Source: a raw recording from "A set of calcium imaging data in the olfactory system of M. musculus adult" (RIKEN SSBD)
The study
The authors use in vivo two-photon GCaMP imaging in adult mice to record sensory neurons, their axon terminals in glomeruli, and mitral/tufted cells, comparing activity during nasal airflow (natural breathing, artificial sniffing or continuous flow) and during odors at several dilutions.

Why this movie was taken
It is one of a series of short scans of the dorsal olfactory bulb in an anesthetized mouse, showing mitral/tufted cell dendrites in glomeruli labelled with GCaMP3 (brighter when calcium rises). No odor is listed; sniff times and airflow condition are unknown. Both panels show the same 509 x 56 µm strip (0.66 µm per displayed pixel, enlarged 3x). Top: fluorescence in gray, fixed contrast, lightly smoothed. Bottom: dF/F against the mean of the whole movie, after a 5 µm blur: black no change, red +12%, yellow +32%, white +60% or more, blue -10%, cyan -20%. There are 120 frames, 0.061 s apart, 0.0 to 7.3 s. The baseline is the movie's own mean, not a rest period, and detector offset is not subtracted. Motion and bleaching are uncorrected, so slow or strip-wide changes need not be neural. No glomerulus is outlined or labelled.

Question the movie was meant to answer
Without a listed odor, does the calcium signal in mitral/tufted cell dendrites change over time, and if so where and with what timing?

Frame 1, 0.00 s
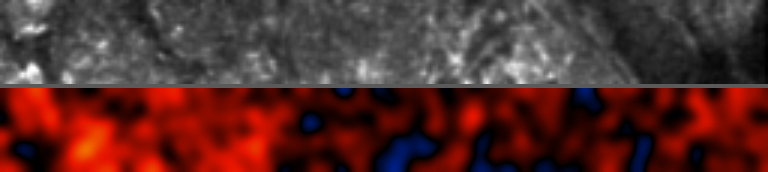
Mitral and tufted cells, the output neurons of the olfactory bulb, are being caught here with calcium above their own movie average in one part of the strip. Each of these cells typically sends one apical dendrite into a single glomerulus, where its tuft receives glutamate from sensory axons that share one odorant receptor. Depolarization and spikes that spread into the tuft open calcium channels, and GCaMP3 brightens; at body temperature the isolated protein lets calcium go with a half-time near 130 ms [PMC4630588], so a tuft can dim within a few tenths of a second once calcium clears. Periglomerular and short-axon cells shape this drive. In other work, sensory neurons also respond mechanically to airflow, so breathing alone can drive glomeruli [PMC7378796]; the recording asks whether activity fluctuates with no listed odor.

The grainy, bright neuropil is probably dendritic tufts, while the dark oblique bands near the opposite, dimmer end are probably vessels or weakly labelled tissue. Across roughly the third of the strip that includes the brightest clumps, the dendrites average about 8% above their mean, reaching about 20% in a patch a few tens of micrometres wide. Elsewhere they lie only 2–4% above it, with patchy, noise-like deviations. The raised region could be one or more glomeruli already active when the scan began, but a single frame cannot separate that from unbleached early signal or tissue motion.

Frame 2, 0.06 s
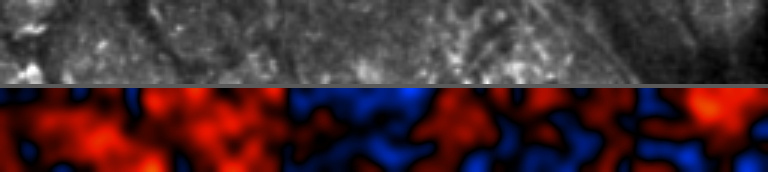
The tufts in the third of the strip that includes the brightest clumps still hold calcium about 6% above their average, with patches near 12%, so this elevation is not single-frame noise. It stops at nearly the same steep edge as before, whereas the neighbouring mid-strip neuropil has slipped from near its mean to slightly below. The raised zone is nearly 190 µm long and lies on both sides of a dark oblique gap. Mouse glomeruli are typically under 100 µm across, with a median effective diameter near 78 µm [PMC12686850], so it probably includes tufts of two or more glomeruli, perhaps sharing a common drive such as airflow.

The tissue around the brightest clumps fell from about 6% to 2% above its mean within 61 ms. GCaMP3 usually decays more slowly than that, so noise or slight tissue movement is likelier than calcium clearance. Near the opposite end, a small patch of neuropil rose to roughly 13% above its mean, but that tissue is dim and one frame cannot establish a response.

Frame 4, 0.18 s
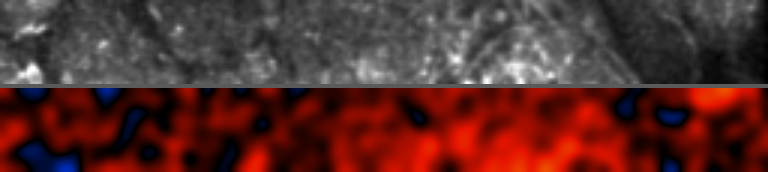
Mitral and tufted tufts in the middle and beyond it, toward the dim end, have probably begun a new calcium rise while the initially active third has decayed. That third sank from about 6% to 2% above its mean by 0.12 s and stays near 3%. Meanwhile, dendrites beside the dark oblique band rise from about 2% to 8% above their mean, with patches near 13%. At 0.12 s only one edge of this tissue is raised; because each frame is drawn line by line across the strip's short width, that edge was simply sampled last, so the calcium need not be spreading. A rise over one or two frames suits calcium entry reported by GCaMP3.

Between the two regions, a mid-strip zone about 95 µm wide, sharply bounded and perhaps one glomerulus, stays slightly below its mean until 0.12 s, then climbs to about 5% above it in one frame. Because the two regions change in opposite directions, bleaching or a uniform brightness change alone is unlikely; glomeruli with different timing relative to airflow would fit, though uneven tissue motion could contribute. The patch near the dim end has persisted, making single-frame noise less likely there.

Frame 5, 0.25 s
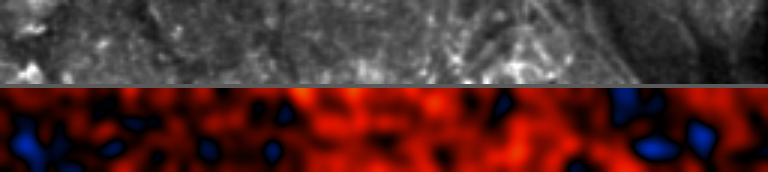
The mitral and tufted tufts of the mid-strip zone are now gaining calcium, about one frame behind the tissue beyond them. These dendrites were below their mean at 0.12 s and about 5% above it at 0.18 s; they now average about 7%, with patches near 11%. Their neighbours beside the oblique band, which rose first, sag slightly to 6–7%, while the initially active third settles 2–3% above its mean.

The rise stops at the same steep edge that bounded the first elevation, with the contrast now reversed. A border that holds while the signs on its two sides swap fits separate glomeruli whose sensory input or local inhibition differs in timing, perhaps within one breath. The scan cannot have made this edge, because its lines run along the strip and cross the border.

The dim-end patch has dropped by about a third, which weakens the earlier case for a sustained response there.

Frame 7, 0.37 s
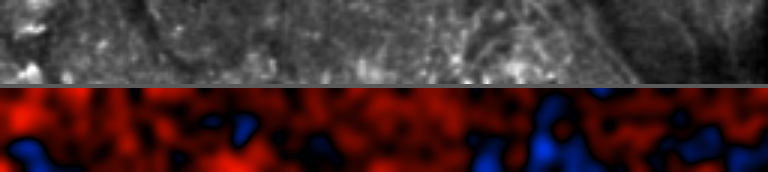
The mitral and tufted tufts in the middle of the strip and toward the oblique band lose their elevation within two frames, so the rise was brief. Mid-strip dendrites slide from about 7% above their mean to 3%. Those beside the oblique band, which rose first, drop furthest, from a peak of 8% at 0.18 s to near their mean, with patches about 5% below. First up, first down fits glomeruli offset within one breath. Their signal halves in roughly 0.13 s, close to the 131 ms half-time of GCaMP3 itself at 37 °C [PMC4630588], so calcium must leave the tufts quickly, but the fall is not too fast for the indicator. The bright, fine processes there lose contrast as they dim without shifting sideways; a small movement through the focal plane could still contribute.

On the other side of the former edge, the tufts across the dark gap hold about 3–4% above their mean; a patch about 50 µm wide touches roughly 9% at 0.31 s and is already sinking, so no response is established there. The steep border has faded only because both sides now sit at similar levels.

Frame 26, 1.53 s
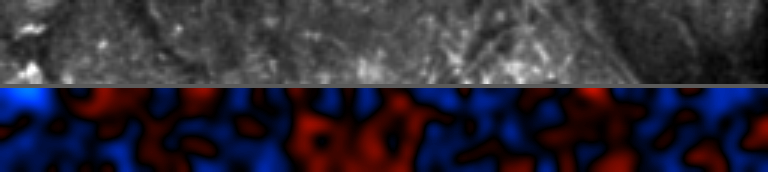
Mitral and tufted tufts beside the oblique band and in mid-strip rise and fall together through repeated short swings. The tissue beside the band peaks at 0.55, 0.92 and 1.23 s, at about 10%, 5% and 5% above its mean, with dips of 2–6% below in between; with the first peak at 0.18 s, this makes one swing about every 0.35 s. Anesthetized rodents breathe at 2–4 Hz [PMC7378796], so airflow-driven input on each breath probably sets the pace. Mid-strip tufts peak with them or up to a frame later. The processes hold their positions to a fraction of a micrometre, though movement through focus is not excluded.

The tufts across the dark gap do something else: between 0.55 and 0.74 s they climb over about 80 µm, a glomerulus-sized zone, to roughly 8% above their mean with a peak near 20%. They stay up for three frames while the swinging tissue has already fallen below its mean and the tufts beside the brightest clumps sit 1–3% below theirs. A rise confined to one such zone, with its own timing, is good evidence for local calcium entry.

Under both, the mild elevation of the first half second is gone by about 0.8 s; falling activity or bleaching would look the same. At 1.53 s most tufts scatter around their mean and the mid-strip ones are just starting up again, at about 2%.

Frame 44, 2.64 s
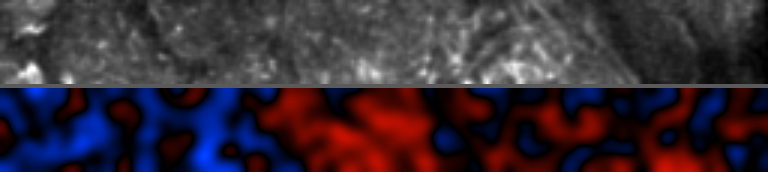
Mitral and tufted tufts in mid-strip take the strongest swing of this interval almost alone. At 1.59 s the whole zone, about 95 µm wide, brightens to roughly 9% above its mean and is still near 6% one frame later, while the tufts beside the oblique band reach only 3% and those beside the brightest clumps stay 1–3% below. Straight borders on both sides, with only one zone bright, fit a single glomerulus driven more strongly on that breath.

Both zones then keep swinging about every 0.34 s. The tissue beside the oblique band falls 7–8% below its mean at 1.84, 2.15 and 2.51 s, and the mid-strip tufts fall 4–5% below at nearly the same times. At 2.51 s the rest of the strip also sits 3% or so below, a shared part that movement or slow dimming could explain. A structure a few micrometres wide beside the brightest clumps runs against the others, up about 10% from 2.39 to 2.51 s; it may be a small cell or process with its own activity, or an edge shifting through focus.

At 2.64 s the mid-strip tufts rebound to about 5% above their mean while those beside the band reach only 1% and the early third stays about 2% below. The same zone has now come up alone twice, within the same borders, which strengthens the case for a local glomerular response.

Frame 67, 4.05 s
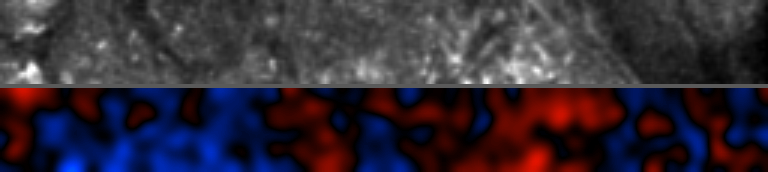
Mitral and tufted tufts beside the oblique band and in mid-strip keep swinging on every probable breath, but their balance shifts. The mid-strip tufts first hold their elevation: about 7% above their mean at 2.70 s and still 4% at 2.76 s, when those beside the band are already 3% below. From there both zones fall and recover about every 0.34 s. The tissue beside the band dips 6–7% below its mean at 2.82, 3.16 and 3.5 s but only 4% at 3.86 s, while its peaks climb from near zero at about 3.35 s to 3% at 3.68 s and 6% at 3.98 s. The rhythm is steady, so what changes is the level it rides on, as if tonic activity in that glomerulus were recovering, though slow drift of the tissue would also raise it. A recovery rules out bleaching as the main cause there.

Mid-strip peaks fade to about 1–3% over the same swings, so the two zones share a clock but vary independently in size. Uniform movement would not easily do this; different strengths of input or local inhibition would.

The tufts beside the brightest clumps and across the gap stay 1–5% below their mean throughout, with no clear swing of their own.

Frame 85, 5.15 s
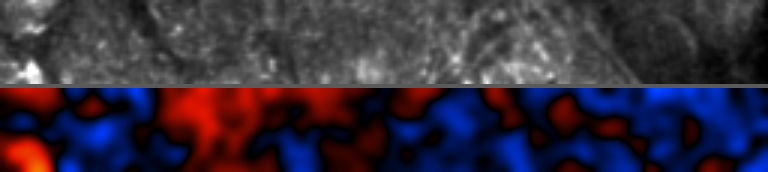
The mitral and tufted tufts next to the brightest clumps probably receive a transient local drive, the movie's strongest case so far for a glomerular calcium response. These dendrites were below their mean at 4.05 s. They jump to about 7% above it at 4.66 s and peak at 10% at 4.84 s, near 28% at the hottest point, while most other tissue returns near or below its mean. The zone, about 85 µm wide, ends at the dark oblique gap, so tufts on its two sides, raised together at the start, can behave independently. Bleaching cannot explain this recovery.

The response halves in about 0.12–0.15 s and is gone by 5.15 s, near the limit of GCaMP3, so the drive stopped abruptly. The brightest clump itself, about 13 µm wide and probably a cell body at the glomerular margin, behaves differently: it starts up near 4.4 s, reaches roughly 17% by 4.8 s and is still about 14% above its mean at 5.15 s. A cell body clearing calcium more slowly than thin dendrites would fit.

The tissue beside the oblique band and the mid-strip keep their 0.34 s swings, with a deep mid-strip dip of 7–8% at 4.23 and 4.54 s. After their peak at 5.03–5.09 s the tufts across the gap rise to 5–6% and hold through 5.15 s, when the others have already fallen. This order looks like a sweep, but it combines the regular swing with a separate response in the third glomerulus.

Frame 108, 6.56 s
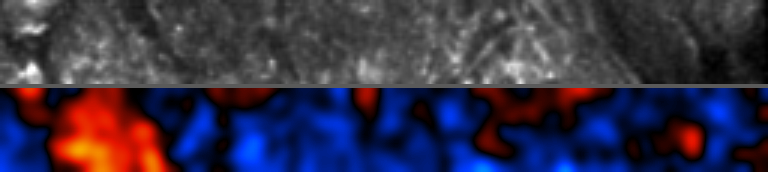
Mitral and tufted tufts beside the brightest clumps probably receive their local drive again. The response that peaked at 4.84 s recurs in the same place about 1.7 s later, close to five of the 0.34 s swings seen elsewhere, so it may need a particular breath. Calcium climbs here over three to four frames from 6.44 s, averaging about 10% above the mean at 6.56 s with a peak near 25%. The raised zone, about 80 µm wide, stops along the slanted gap while most other tissue sits below its mean. Its structures brighten in place, without a sideways shift. The size, ramp and repetition suit one glomerulus, although axial movement could add to it.

Tufts across the gap rose first: from 6.13 to 6.25 s they average 5–7% above their mean, peaking near 16%, while the mid-strip falls 5% below. They are back near their mean by 6.38 s and below it now. The two neighbours thus respond roughly one swing apart, which favours separate glomerular drive over shared motion.

The tissue beside the oblique band peaks near 5.39, 5.76, 6.07 and 6.44 s, and mid-strip tufts largely with it, continuing the probable breathing rhythm. The brightest clump, still raised at 5.15 s, drifts back to its mean only by about 5.8 s, far more slowly than its neighbouring dendrites.

Near the dim end, a stretch about 10 µm long of a thin process brightens from 6.25 to 6.50 s; calcium in that one process or a local change of focus could do this.

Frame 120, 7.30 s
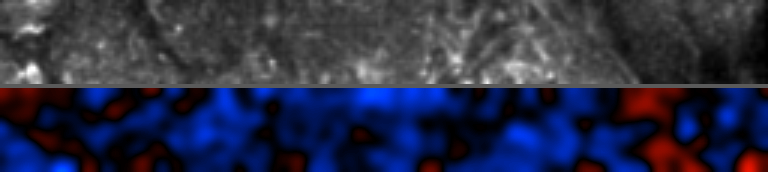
The mitral and tufted tufts beside the brightest clumps lose their second calcium rise, probably as their local drive ends. They hold about 10% above their mean through 6.62 s, halve at 6.68 s and are back at it by 6.87 s, where they stay. Losing the elevation within about 0.3 s resembles the first event and is near the limit of GCaMP3. A third rise at the same 1.7 s spacing would fall after the movie ends, so a rhythm in this glomerulus remains untested.

Dendrites beside the oblique band and in mid-strip do not share this course. Both sit about 5% below their mean while the local response is high, swing up to 5–7% above at 6.80 s, fall 5–6% below by 6.99 s, and return to 2–3% above at 7.11 s before sinking again. Peak to peak this is again just over 0.3 s, so the probable breathing rhythm runs to the end of the recording whether or not the neighbouring glomerulus responds. The tufts across the gap join only the 6.80 s peak, at about 4%.

Most tufts end 1–4% below their mean, which need not indicate inhibition, because earlier elevations raise that baseline. The local rises, each bounded to one glomerulus-sized zone, remain the best evidence for glomerular activity without a listed odor.

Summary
Mitral and tufted cells gather olfactory nerve input in glomerular tufts, where depolarization admits calcium and GCaMP3 brightens; airflow alone can provide such drive in other work [PMC7378796]. The strip divides into zones about 75–100 µm wide, the size of single glomeruli, that keep their borders and have different time courses. Tufts beside the brightest clumps and across the dark gap start about 8% above their mean and settle within 0.2 s. Later each responds on its own: across the gap at 0.61–0.74, 5.09–5.15 and 6.13–6.25 s, beside the clumps at 4.66–4.97 and 6.50–6.74 s, averaging 5–10% with peaks of about 12–28%. The brightest clump, probably a cell body, rises from about 4.4 s and fades only by 5.8 s.

Tissue beside the oblique band and in mid-strip swings 21 times, every 0.34 s (2.9 Hz), by about 4–5% either side of its level. Breathing in anesthetized mice has been measured at 150–183 per minute and heartbeat at 236–284 [PMC8222234], so this rate suits breathing. Tissue beside the band was also dimmer from about 1 to 3.8 s and brighter afterwards, so its change is not simple bleaching.

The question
Yes, the signal changes without a listed odor, in two ways: a 2.9 Hz swing in the mid-strip and oblique-band zones, and irregular transients lasting a few tenths of a second in the two zones nearer the clumps. Calcium is the likelier source of both. The zone beside the clumps shows almost none of the 2.9 Hz swing, sideways movement is only about 0.1 µm and does not follow the signal, and structures of all brightness rise together within the active zones. The falls fit GCaMP3, whose half-time is 131 ms at 37 °C [PMC4630588]. Movement through focus is not excluded. Three other scans without a listed odor show 2.7–2.9 Hz swings, strong in some patches and nearly absent in others. Unknown sniff times, airflow and glomerular outlines still prevent assigning the changes to airflow.

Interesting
1. Mid-strip and oblique-band tufts may follow each breath. I am fairly sure of the rhythm and moderately sure that it is calcium. Recording respiration, adding a calcium-independent red marker and switching to continuous airflow would separate neural drive from movement.

2. The local rises beside the brightest clumps are 1.7 s apart, close to five cycles of the faster rhythm, and the second follows a rise across the gap by about one cycle. Their tufts might respond only on some breaths, through varying airflow, local inhibition or slower network activity. Confidence is low with two events. Longer recordings aligned to breathing, then repeated with the nostril blocked, would test this.

3. Tufts beside the oblique band lead mid-strip tufts by about 26 ms, less than half a frame, when the same part of the strip's width is compared. Scan order cannot produce this, because the lines run along the strip and are stepped across its short width. It could reflect glomerulus-specific timing of input within each breath. Faster line scans through both zones, with odor mapping of the glomeruli, would decide.

